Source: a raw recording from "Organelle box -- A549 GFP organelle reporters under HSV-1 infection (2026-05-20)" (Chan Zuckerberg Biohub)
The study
Live A549 human lung adenocarcinoma cells, each well carrying one GFP-tagged organelle marker, are left uninfected or infected with mCherry-tagged herpes simplex virus 1 (HSV-1) at MOI 3 and imaged every 3 h on a spinning-disk confocal.

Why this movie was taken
It is one of 15 infected fields filmed with the LAMP1 marker (well B3); 9 uninfected fields (well A3) are the comparison. The collection pairs organelle reporters with label-free phase during infection; this field was not chosen for what it shows. Four panels of one field: top left, GFP-LAMP1 (lysosomes), a maximum projection that may not span the whole cell depth; top right, phase reconstructed from brightfield, one plane; bottom left, viral mCherry, which fills infected cells, one plane; bottom right, Hoechst (DNA), one plane. There are only 8 frames, at 0, 3, 6, 9, 12, 15, 18 and 21 h after virus was added; 0.349 µm per pixel. Cells can move, divide or detach unseen between frames. Fluorescence is reduced in size, with fixed contrast and gamma 0.7; the brightest parts can saturate. Bleaching, drift and focus are not corrected. Fields of one well may overlap and are not independent replicates.

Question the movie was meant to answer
Do the LAMP1 signal, cell appearance, viral mCherry and Hoechst-stained nuclei change over 21 h after HSV-1 is added, and if so when and in which cells?

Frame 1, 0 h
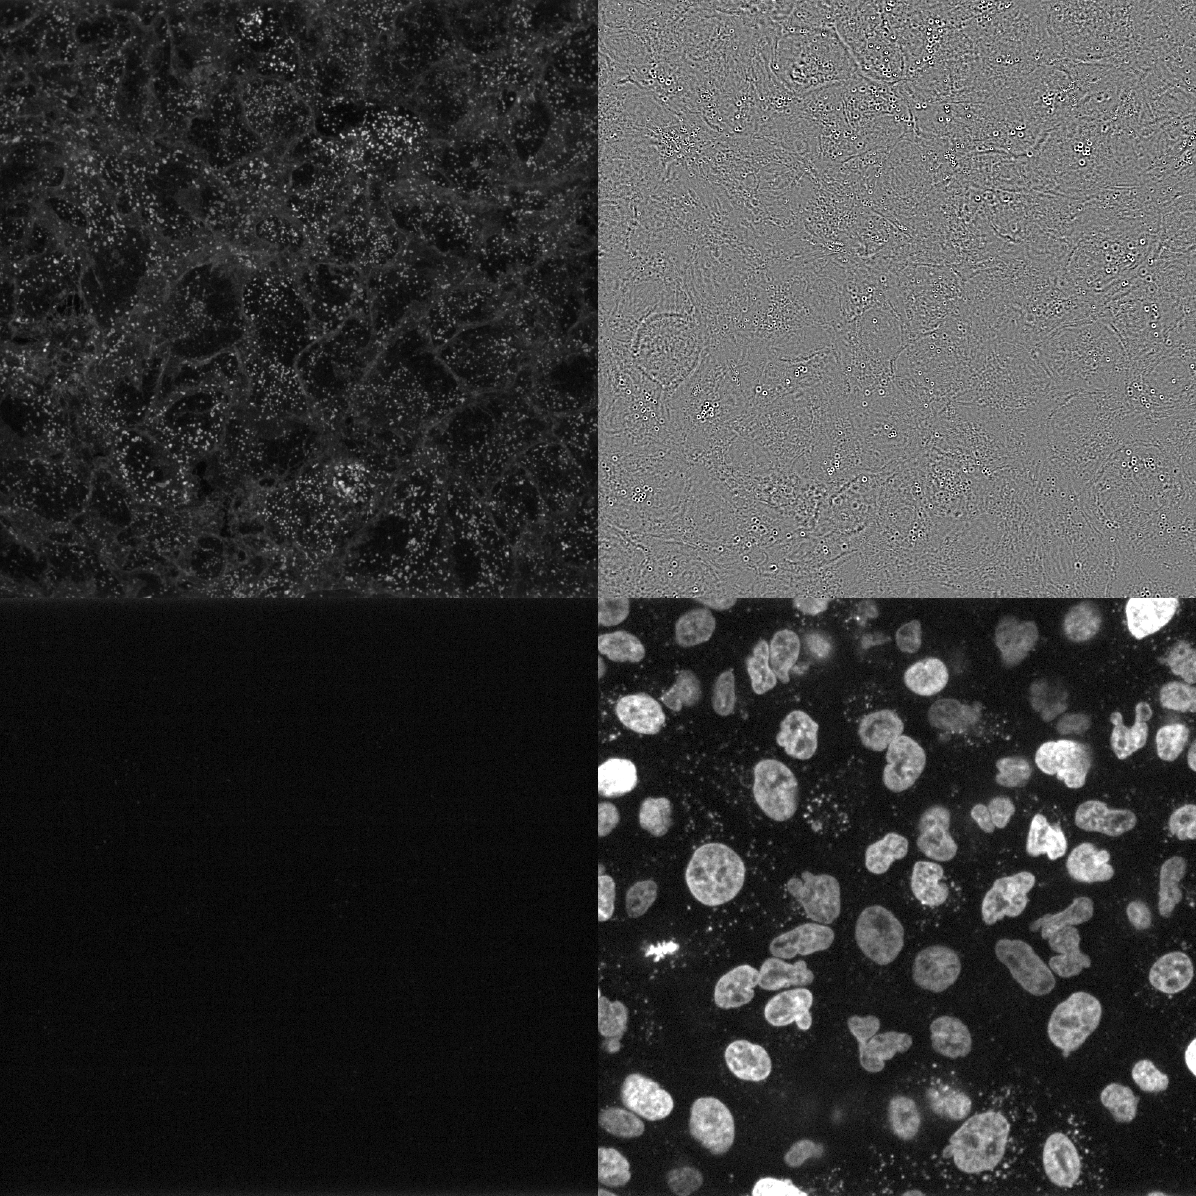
These A549 lung carcinoma cells form a crowded, still-proliferating epithelial layer that shows no sign yet of viral gene expression. LAMP1 is a heavily glycosylated protein of the late endosome and lysosome membrane. It reaches these compartments from the Golgi, partly by way of the cell surface, so its GFP tag marks well over two thousand separate puncta across the field, scattered through the cytoplasm around dark nuclear areas. The fainter haze and lines at cell margins are probably tagged protein at the plasma membrane or in transit. A few cells hold denser lysosome clusters.

Nuclei have mottled chromatin with dark gaps, some of them probably nucleoli, and many are lobed, as expected in an aneuploid tumour line. One cell is in mitosis: its condensed chromosomes form a compact plate, and phase shows the same cell rounded up. Hoechst specks outside nuclei partly coincide with LAMP1 puncta where they are dense, so some are probably dye trapped in acidic organelles.

HSV-1 replicates its DNA in the nucleus and, in other work, displaces host chromatin and redirects membrane traffic for envelopment and exit. The experiment asks whether lysosomes and nuclei change as infection proceeds. Viral mCherry is at background everywhere, as expected before the reporter is made; this cannot tell which cells virus has already entered.

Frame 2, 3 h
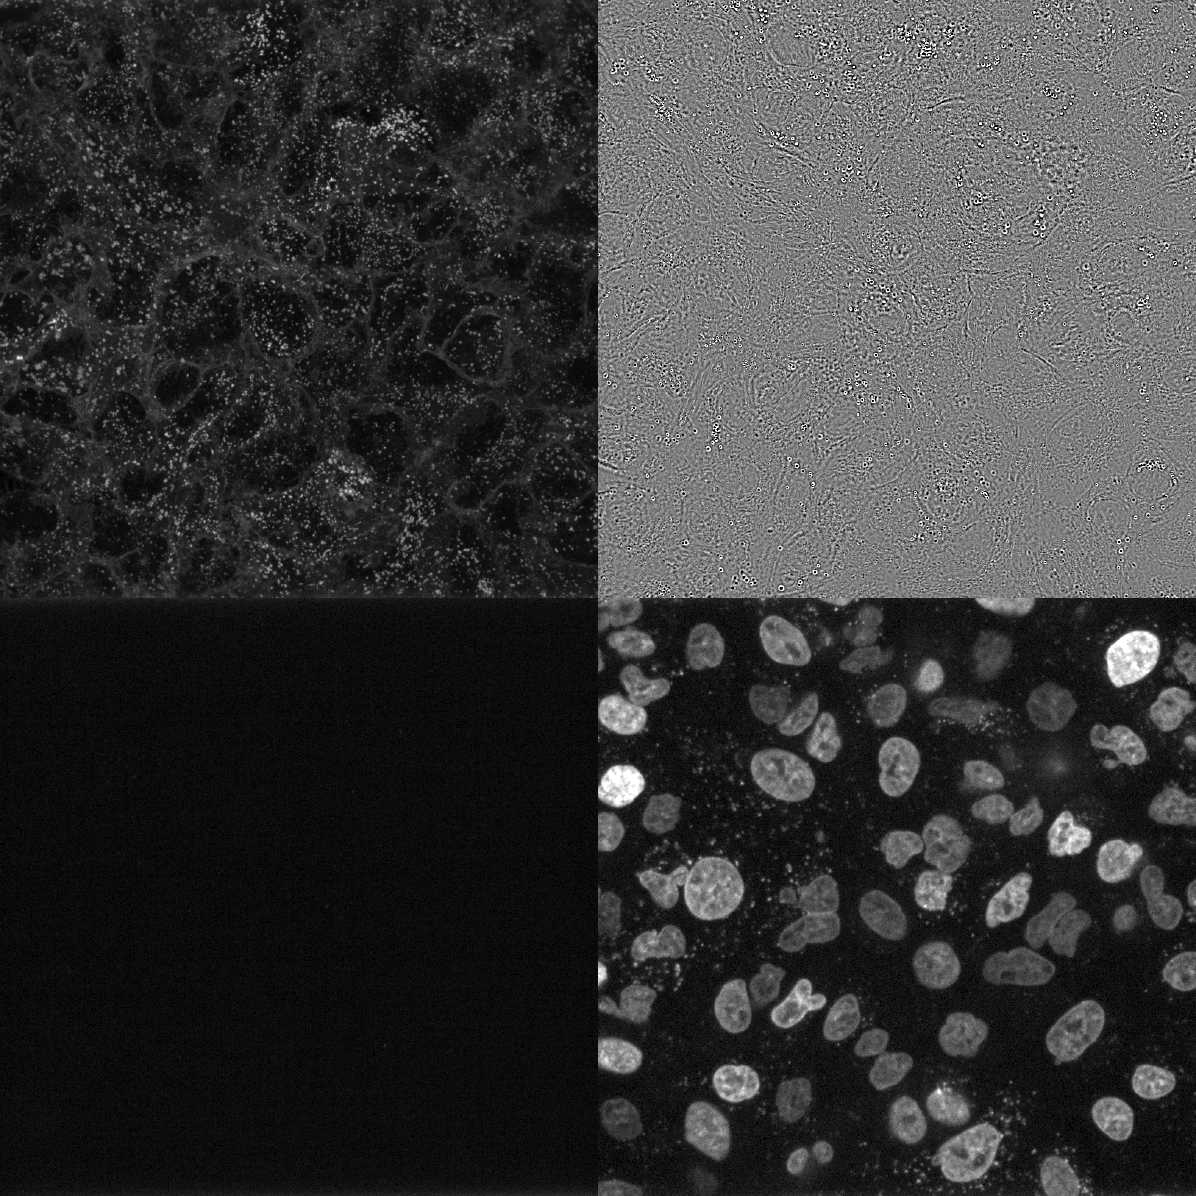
The layer is still in the silent phase of infection, with viral mCherry at background in every cell. In other HSV-1 work, immediate-early genes can be active by now, so viral transcription may have begun in some nuclei, but too little mature mCherry has accumulated to show it.

The lysosomal system keeps its organisation: LAMP1 still marks dispersed puncta around dark nuclear areas, and the two dense clusters seen at 0 h persist. Some cell margins are clearer and coarser puncta appear in a few cells on the left; membrane traffic or a focus shift could explain either.

The condensed metaphase plate is gone, and lobed interphase nuclei now lie in that neighbourhood. The cell probably divided, although its daughters cannot be identified across 3 h. Other nuclei have moved or turned as cells rearranged, but most retain mottled chromatin and dark gaps. Many look somewhat dimmer, which bleaching or focus could cause, so this is not evidence of viral chromatin remodelling.

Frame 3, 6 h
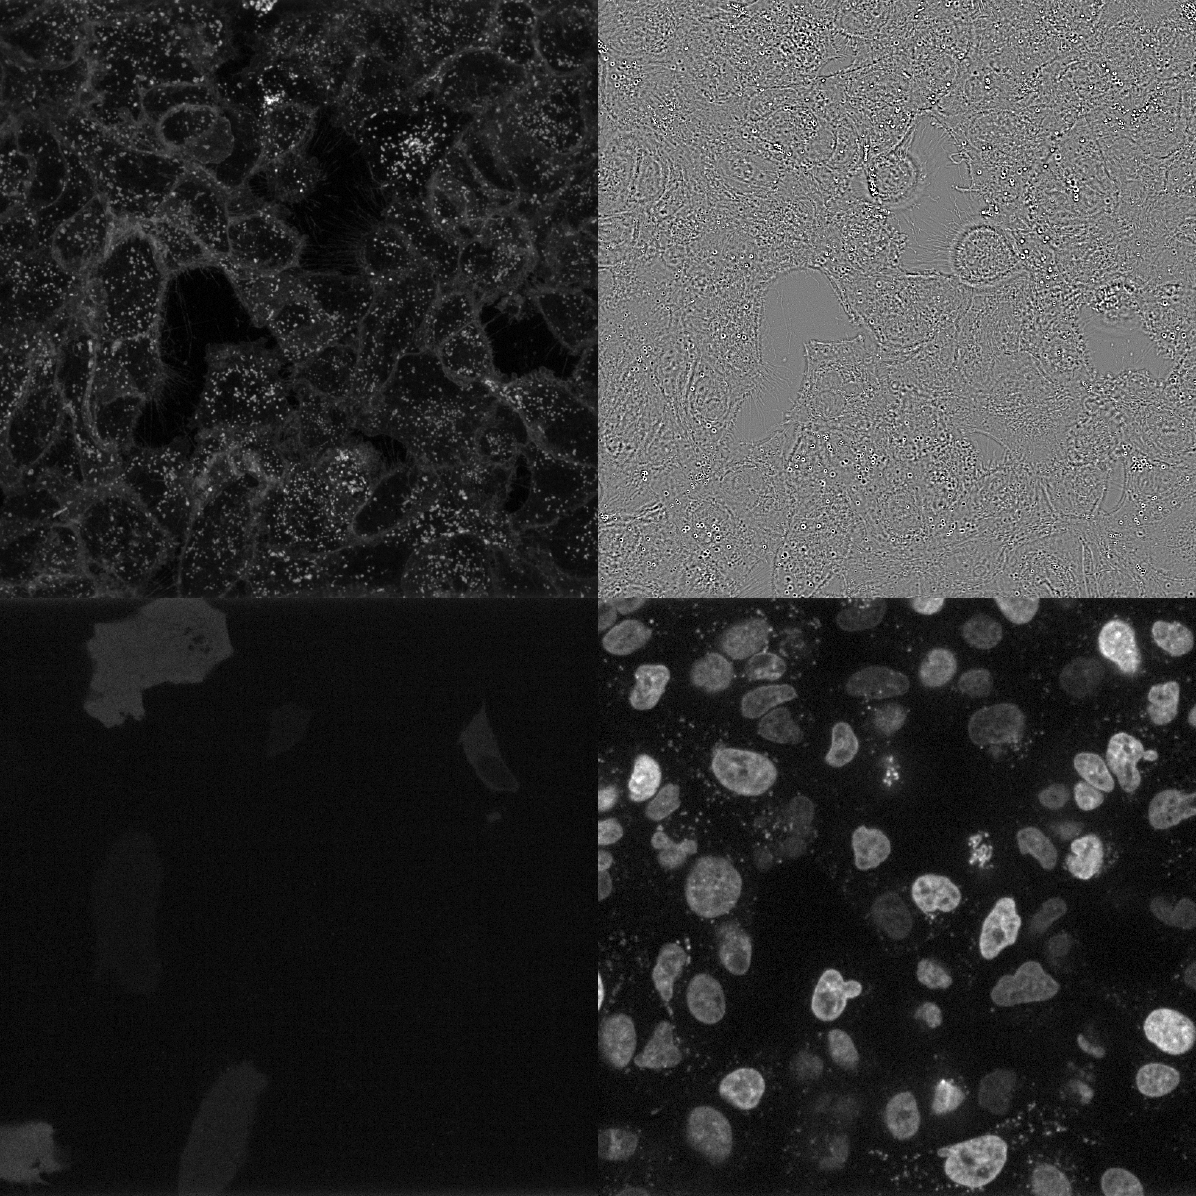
Viral gene expression has become visible in a minority of cells: mCherry now fills about half a dozen cells or patches, strongest near the upper left and lower left, barely above background elsewhere. This spread probably reflects differences in genome dose and onset. Dark cells may still be infected. Several nuclei lie beneath the evenly bright upper-left patch, so it could be neighbouring cells or a multinucleated one.

The layer has also lost continuity. Cells have pulled back or rounded, opening bare gaps, and fine LAMP1-positive strands across one gap are probably retraction fibres. Two rounded cells beside it contain tight clusters of condensed chromatin, fitting early mitosis or apoptotic fragmentation. They lack clear mCherry, so virus cannot be assigned as the cause; early viral effects, mitotic rounding and cell loss remain possible.

LAMP1 puncta remain dispersed, with sharper cell margins but no distinct pattern in mCherry-positive cells. Most interphase nuclei keep mottled chromatin; the dimmer, blurred ones may be out of plane.

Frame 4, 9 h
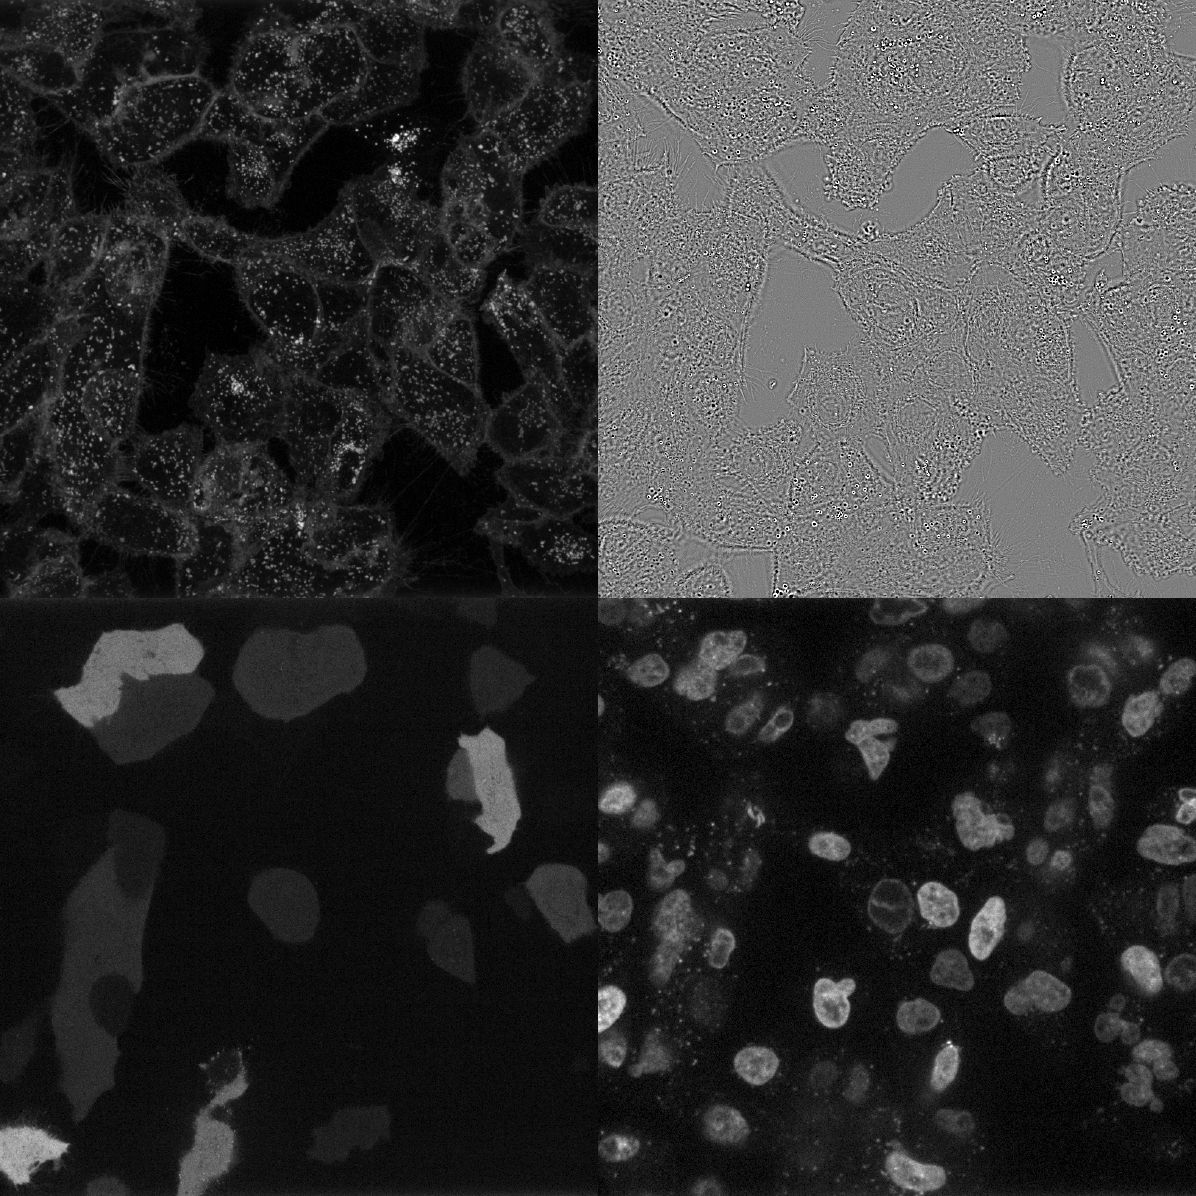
HSV-1 gene expression is spreading through the layer, and some infected nuclei are now visibly reorganised. Viral mCherry has brightened in cells already positive at 6 h and appeared in about ten more cells or patches, covering roughly a quarter of the cell area at very unequal levels. That suits staggered onset from the initial inoculum; in other work at MOI 5, reporter onset differed by more than 3 h between cells (PMC5671993). Early secondary spread remains possible.

Several nuclei have lost their mottled interior and keep Hoechst mainly in a peripheral rim. The clearest, in a newly mCherry-positive central cell, has a thin rim and a strand across a dark interior; a dim, even nucleus lay there at 6 h. Expanding viral replication compartments pushing host chromatin outward probably explain this, as described elsewhere (PMC6832731). mCherry-dark neighbours mostly keep mottled chromatin.

The layer keeps retracting, opening wider gaps crossed by LAMP1-positive fibres, while puncta stay dispersed. One strongly positive lower-left cell is drawn into an hourglass, leaving a crescent and specks of mCherry around a dark, rounded neighbour. Both rounded cells with condensed chromatin are gone; flat cells with irregular, multilobed nuclei now lie at the same places, so they most likely left mitosis with poorly separated chromosomes, although detachment is not excluded.

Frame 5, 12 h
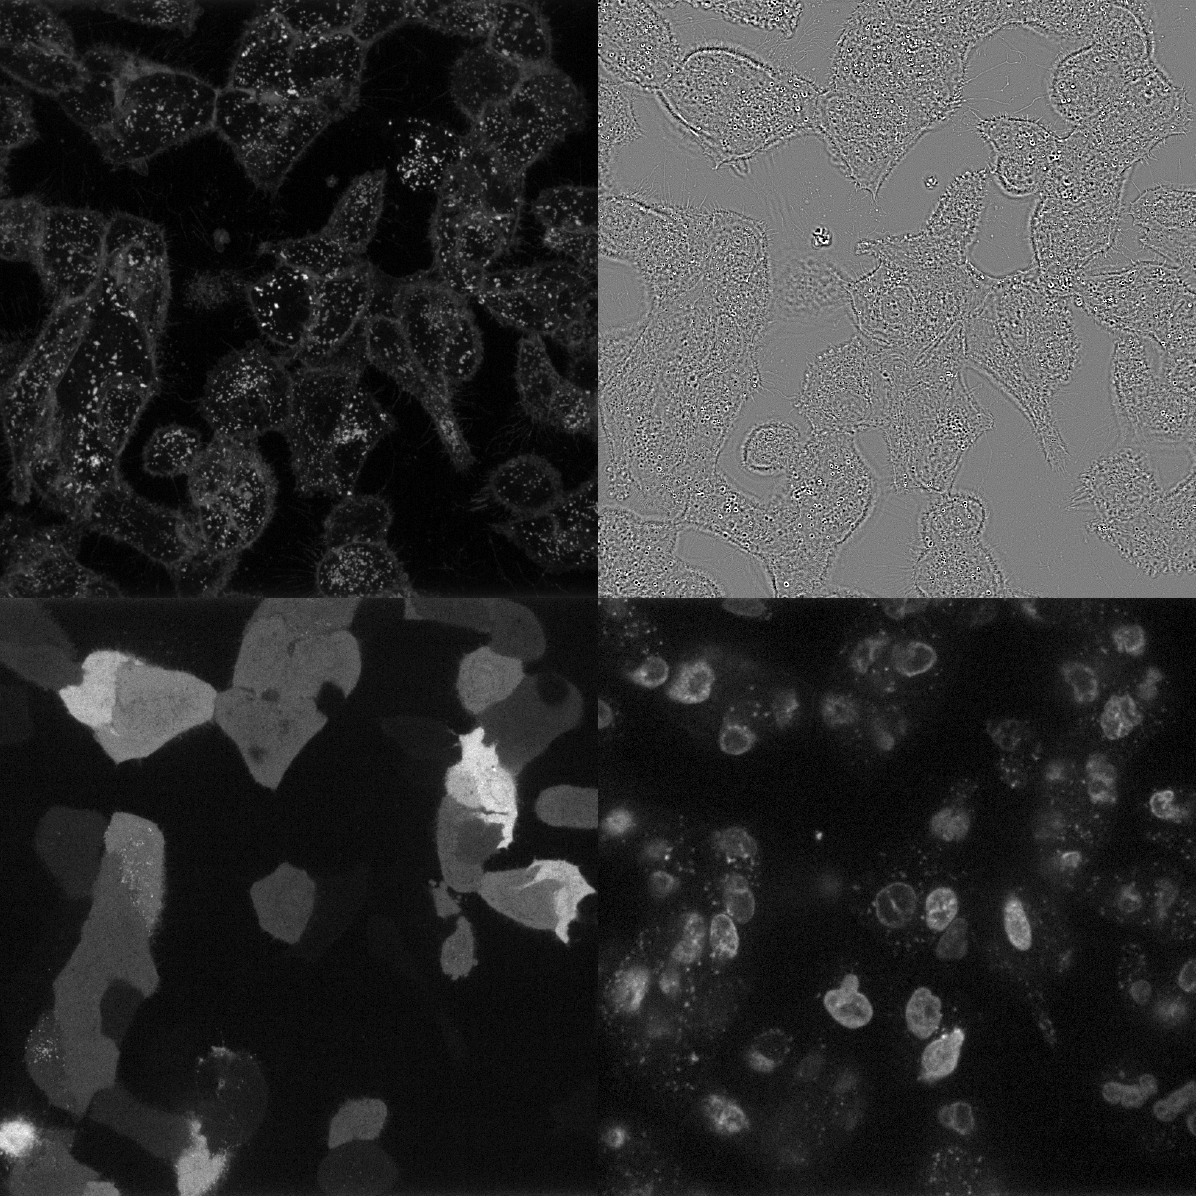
Infection has moved from scattered cells to about half of the cell-covered area. Viral mCherry has brightened in most cells positive at 9 h and appeared in others, including cells beside the upper-central patch and along the right side. These late starters fit either delayed expression from the inoculum or secondary spread.

Cells are contracting into separate islands, and bare gaps now take about a quarter of the field. One mCherry-dim cell tapers into a tail and a mCherry-dark cell has rounded up, so shape loss does not track reporter level. Infection probably weakens adhesion and cytoskeleton, sometimes before mCherry is obvious.

LAMP1 puncta look coarser and brighter in some infected cells, including the long left one and the central one. mCherry puncta are now seen in more cells. In the rounded lower-left neighbour of the hourglass cell, bright fragments lie at the rim and specks over a weak fill, so some puncta may be material taken up from, or overlapping with, an infected neighbour; reporter reaching lysosomes and viral assemblies are alternatives.

Rim-like nuclei are now more common in mCherry-positive cells, and the central one keeps its rim and strand, so chromatin displacement is lasting. The brightest mottled nuclei lie mostly in mCherry-dark or dim cells.

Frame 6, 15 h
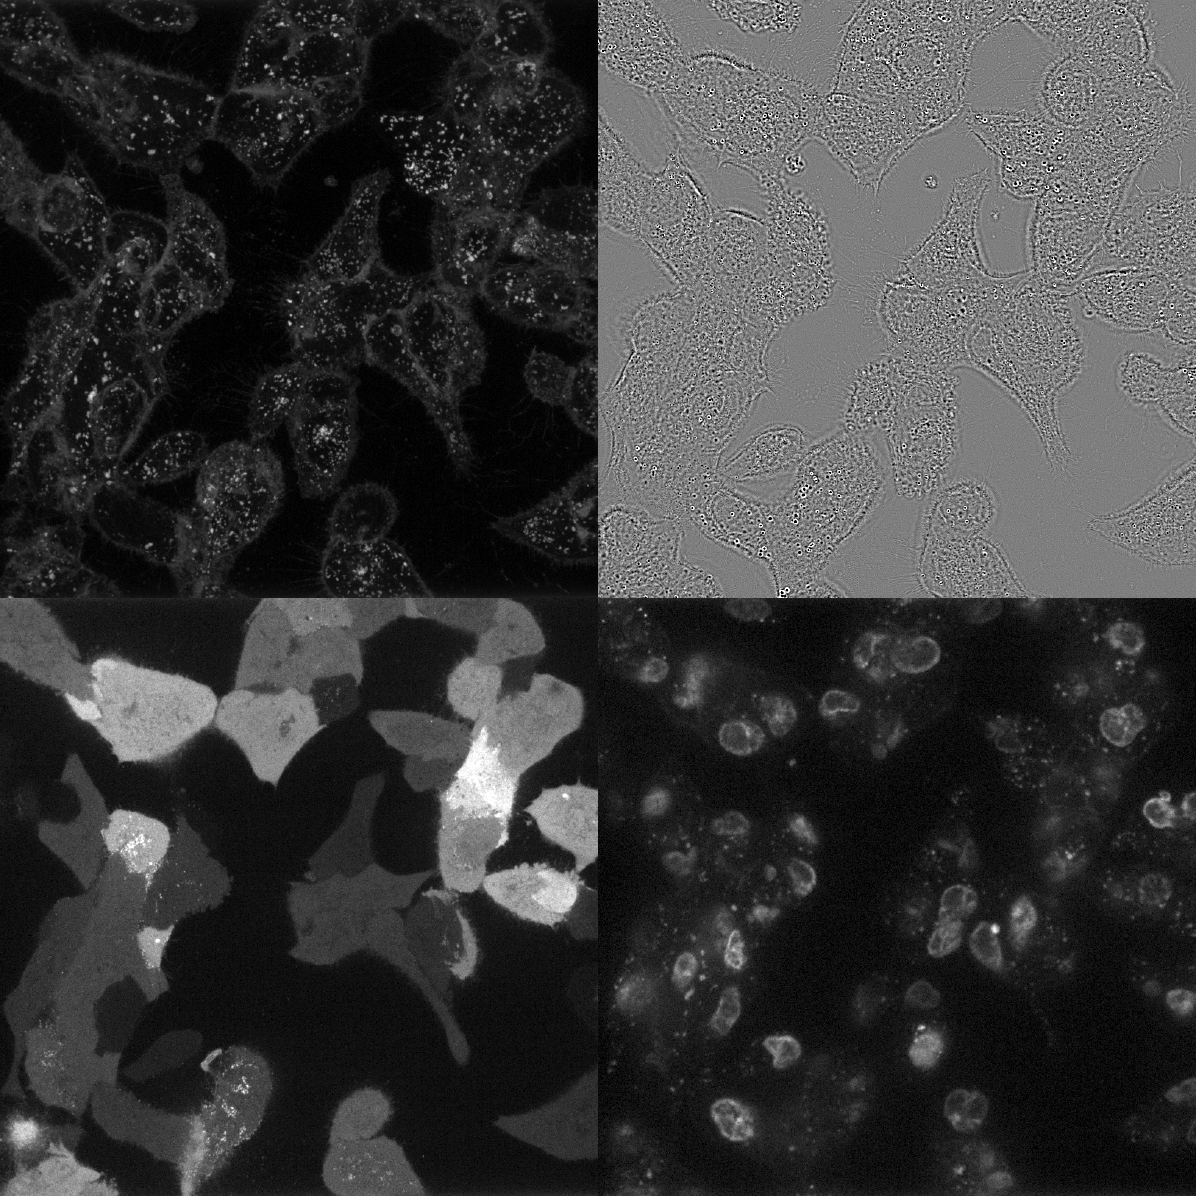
Viral gene expression now reaches about three quarters of the cell area, and some central cells may be fusing. Viral mCherry has brightened across the upper and right-hand cells and newly fills others, including a lower-right cell. In the centre, the bright positive cell no longer stands apart. Almost its 12 h level now extends over an area nearly three times as large, fading along the tail of the tailed cell, and the LAMP1 line that divided it from its right-hand neighbour has gone. Glycoprotein-driven fusion with continued synthesis could explain this, as could movement and new expression. A LAMP1 line still outlines the tailed cell, and the spindle above is only about half as bright behind a sharp border, so neither is clearly joined. The long left patch holds its 12 h level, giving no sign of dilution there.

Rim-like nuclei, several with dark interior compartments, are now the usual form among nuclei in focus, including within the newly positive central group. Two cells just below it stay mCherry-dark, and one keeps a bright, mottled nucleus, consistent with chromatin displacement following infection.

The rounded mCherry-dark cell appears to have re-spread as a faintly positive spindle, so its rounding was probably not lasting viral damage. LAMP1 puncta remain dispersed, while mCherry puncta have become coarser in some cells.

